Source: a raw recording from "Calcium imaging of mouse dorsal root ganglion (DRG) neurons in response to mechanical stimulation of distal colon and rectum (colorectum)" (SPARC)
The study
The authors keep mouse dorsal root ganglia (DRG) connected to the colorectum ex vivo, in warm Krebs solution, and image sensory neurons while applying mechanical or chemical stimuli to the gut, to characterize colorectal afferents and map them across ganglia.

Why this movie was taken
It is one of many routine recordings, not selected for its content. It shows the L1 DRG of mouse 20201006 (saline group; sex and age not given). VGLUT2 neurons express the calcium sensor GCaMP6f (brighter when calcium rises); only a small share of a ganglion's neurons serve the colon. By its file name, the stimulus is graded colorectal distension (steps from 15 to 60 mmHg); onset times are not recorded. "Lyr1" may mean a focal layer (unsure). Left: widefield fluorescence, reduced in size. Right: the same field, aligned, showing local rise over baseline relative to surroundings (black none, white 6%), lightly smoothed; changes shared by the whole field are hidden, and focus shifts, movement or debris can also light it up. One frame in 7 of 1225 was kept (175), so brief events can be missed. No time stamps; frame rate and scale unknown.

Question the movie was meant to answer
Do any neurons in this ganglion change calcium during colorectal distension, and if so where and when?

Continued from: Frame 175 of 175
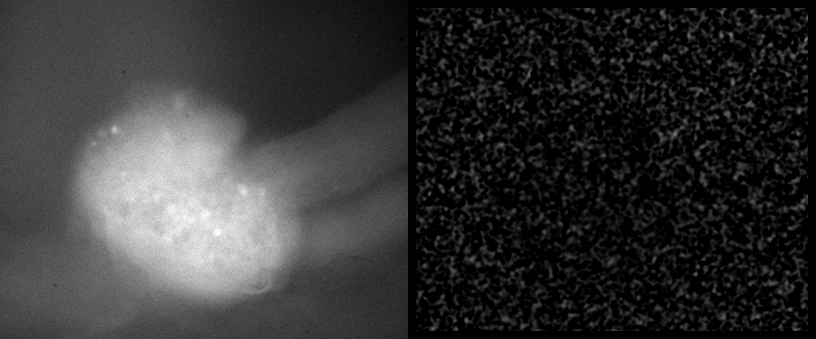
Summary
This L1 DRG holds somata of sensory neurons whose peripheral branches can carry spikes from the gut. Spikes reaching a soma should open calcium channels and brighten GCaMP6f; pumps and buffers then lower calcium again. Most of the ganglion stayed quiet. A marginal neuron was raised from frame 1, dipped at about 14 to 17, was high again until 40 and, after a partial dip, fell to background by 51. It held a second long bout from about 64 to 83, then made short ones near 87 to 91, 94 to 95, 99 to 102, 113 to 117 and 163 to 171. An inner neuron was active from 2 to 16 and, with lapses, from 20 to 55, then briefly at 73 to 75 and 130 to 133. Three separate cells on the trunk side were weakly active in turn (1 to 24 and 33 to 38; about 88 to 102; about 138 to 164), and a broad, probably out-of-focus rise appeared deeper at 34 to 60.

The whole ganglion was displaced and released four times, at about frames 9 to 31, 40 to 64, 73 to 97 and 105 to 129, each time further. These probably record the four distension steps, and they light up fixed dust, most strongly at 106 to 128. Bouts of spiking, probably spontaneous, best fit the calcium pattern.

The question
Neurons in this ganglion do change calcium, but no step-locked distension response was found. The marginal and inner cells change convincingly, because each soma also brightens in the direct fluorescence; the trunk-side cells are weaker but have compact outlines. Onset times are not recorded, yet the four displacements are abrupt, nearly regular (about 32 kept frames apart) and graded in size. Each lasts some 4 to 5 s if the recording lasts 30 to 35 s, close to the four 5 s steps of 15 to 60 mmHg in this group's published protocol (PMC6513768). A second recording of the same ganglion, labelled Lyr2, shows the same displacements at nearly the same frames, so they are very probably stimulus-timed. Against that timing, no neuron was raised consistently during the steps or graded with them. The marginal neuron was fully active before the first step, silent through most of the second and strongly active after the last, and in the second recording it and the inner cell were active at different times. A single transient (inner cell at 73, marginal cell at 113) could still be a weak response. Few distension responders are expected here, since muscular stretch afferents are rare in the splanchnic pathway that thoracolumbar ganglia serve (PMC6288476). Cells out of focus may be missed.

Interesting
1. The marginal neuron alternates long bouts with silences, then fires shorter bouts, yet rebounds strongly at 164 to 167. It may have an intrinsic or peripheral spike generator, perhaps sensitized by dissection. I am fairly sure of the pattern, unsure of the cause. Blocking the nerve between gut and ganglion would locate the source; in inflamed mice, lidocaine on the nerve silenced spontaneous DRG firing (PMC11017743).

2. The ganglion's own movement appears to be a pressure record. Confidence is fairly high for the timing, because it repeats in a second recording, and lower for which step is which pressure. A logged pressure trace would test it, and if confirmed, displacement could time the stimulus in other recordings where the ganglion moves.

3. Calcium falls together at about 13 to 16 in three cells, shortly after the first displacement, although most other bouts are independent. This could be a pause at pressure onset, a slight focus change or chance; confidence is low, since the later steps and the second recording show no consistent pause. Repeated steps at one pressure, with focus tracked, would decide.

4. The marginal cell's bright neighbour shows no clear calcium bout. It may be a healthy silent neuron rich in sensor, a damaged cell with saturated GCaMP, or autofluorescent. High potassium at the end, with a viability dye, would distinguish these.

